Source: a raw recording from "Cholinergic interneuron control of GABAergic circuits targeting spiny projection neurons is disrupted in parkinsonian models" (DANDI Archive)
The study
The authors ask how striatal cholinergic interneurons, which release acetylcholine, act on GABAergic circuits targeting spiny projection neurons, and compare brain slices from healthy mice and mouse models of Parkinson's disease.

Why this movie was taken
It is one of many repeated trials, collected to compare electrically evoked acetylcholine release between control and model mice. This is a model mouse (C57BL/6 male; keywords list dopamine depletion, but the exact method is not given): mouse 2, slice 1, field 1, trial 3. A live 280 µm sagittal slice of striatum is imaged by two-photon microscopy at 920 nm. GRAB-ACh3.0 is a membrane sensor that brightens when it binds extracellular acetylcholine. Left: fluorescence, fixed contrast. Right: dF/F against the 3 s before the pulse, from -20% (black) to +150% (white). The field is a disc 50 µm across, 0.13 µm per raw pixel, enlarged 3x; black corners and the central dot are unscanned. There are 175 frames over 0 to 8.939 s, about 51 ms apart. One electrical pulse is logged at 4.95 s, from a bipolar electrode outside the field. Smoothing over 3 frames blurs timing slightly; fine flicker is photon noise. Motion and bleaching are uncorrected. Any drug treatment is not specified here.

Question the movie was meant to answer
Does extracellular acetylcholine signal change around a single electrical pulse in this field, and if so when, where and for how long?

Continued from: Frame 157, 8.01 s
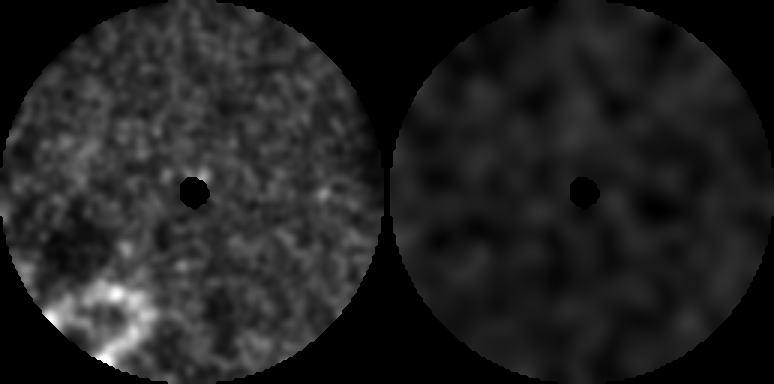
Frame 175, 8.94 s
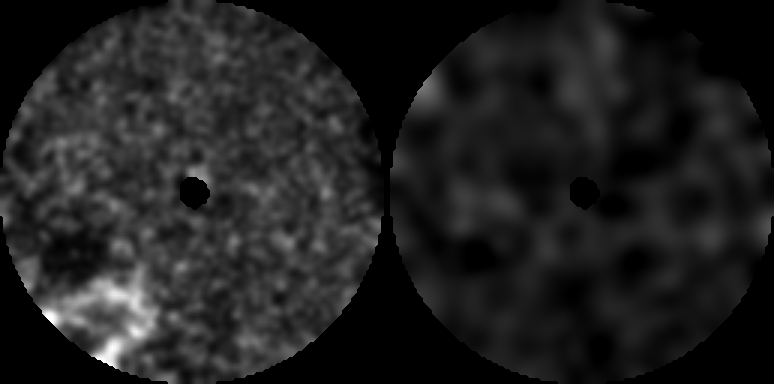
The striatal tissue ends the recording at rest, with extracellular acetylcholine signal marginally below its pre-pulse level four seconds after the pulse. GRAB-ACh3.0 dF/F stays flat at about -3% through 8.78 s, which slow bleaching can explain. The stronger mottling at 8.94 s pairs brighter patches with darker ones and has no time to persist; the last frame probably has fewer neighbours to smooth with, so it is noisier and shows no new release.

The whole sequence fits one synchronous discharge of many cholinergic axons: a near-uniform rise peaking within about 0.1 s of the pulse at an average of +69%, halving roughly every 0.13 s, and near baseline by 0.8 s. Acetylcholinesterase probably did most of the clearing, with sensor unbinding shaping the visible decay. These axons can therefore still release acetylcholine strongly in this model mouse. Whether they release more or less than in healthy mice, and how GABAergic circuits responded, cannot be judged from this single trial.

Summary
Cholinergic interneurons spread densely branched axons through the striatum. The acetylcholine they release acts on nicotinic and muscarinic receptors until acetylcholinesterase hydrolyses it. Here GRAB-ACh3.0, on neuropil membranes, reports that extracellular acetylcholine.

From 0 to 4.83 s the tissue rested, showing only flicker and a slow decline of about 7%, most of it in the first second, that resembles bleaching. There was no synchronous release, although tonic firing could be hidden in the baseline. Around the pulse logged at 4.95 s, axons throughout the field released together. The sensor signal first rose at 4.88 s, an apparent lead explained by frame smoothing, and averaged about +65-69% across the neuropil at 4.98-5.03 s. By 5.09 s it was falling everywhere, and it then halved about every 0.13 s, to about +13% at 5.34 s and near baseline by about 5.75 s. This fits brief release followed by hydrolysis and ligand unbinding, which the trace cannot separate. No second release or resolvable dip followed through 8.94 s. The strongly expressing cell responded weakly, by about +17%.

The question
Yes: the acetylcholine signal rises once, field-wide, around the pulse. The movie answers this clearly for occurrence and duration, and partly for exact onset and location. Neuropil is flat through 4.83 s, rises from 4.88 s, peaks at about 4.98-5.03 s, is still high but falling at 5.09 s, mostly gone by 5.34 s and near baseline by 5.75 s, so the visible response lasts about 0.8 s. It covers the whole field, weakest in the strongly expressing cell. The centre appears to rise up to a frame before the rim, but recordings from other fields and from control mice show the same pattern, so it probably reflects scan order. Smoothing and scan timing prevent a true latency or a secure hotspot, and sensor kinetics limit the duration of free acetylcholine. Two control trials peaked near +79% with half-lives of about 0.15 and 0.26 s, and two other model trials near +90% with about 0.2 s. That spread is wide, and a handful of single trials cannot show whether the dopamine-depletion model alters release.

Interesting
1. The neuropil rises and falls almost uniformly once scan order is allowed for, without a travelling front. Many intermingled varicosities probably release together, so neighbouring GABAergic interneurons may share one acetylcholine pulse. I am fairly confident of the uniformity, less of the cause. Blocking sodium channels with tetrodotoxin, using faster line scans and moving the electrode would test axonal recruitment.

2. The strongly expressing cell brightens by only about 15% while nearby neuropil brightens far more (5.09 s). Its position barely changes, another recording registers brighter signals than this ring typically gives, and very bright structures also respond weakly in another field of this mouse. Sensor trapped inside the cell or already occupied therefore seems likelier than movement, detector saturation or local protection from acetylcholine; confidence is moderate. Applied acetylcholine with acetylcholinesterase blocked, and a membrane-impermeant way to quench surface fluorescence, would test this.

3. No sustained dip follows the response. The interneurons may not pause, or tonic acetylcholine may barely occupy the sensor. I am moderately sure no large dip occurred, because allowing for the slow drift leaves the signal within about 1.5% of baseline from 5.9 s, but noise could mask a small one. Recording interneuron firing during imaging would test for a pause, and a muscarinic antagonist that blocks the sensor would reveal tonic occupancy.

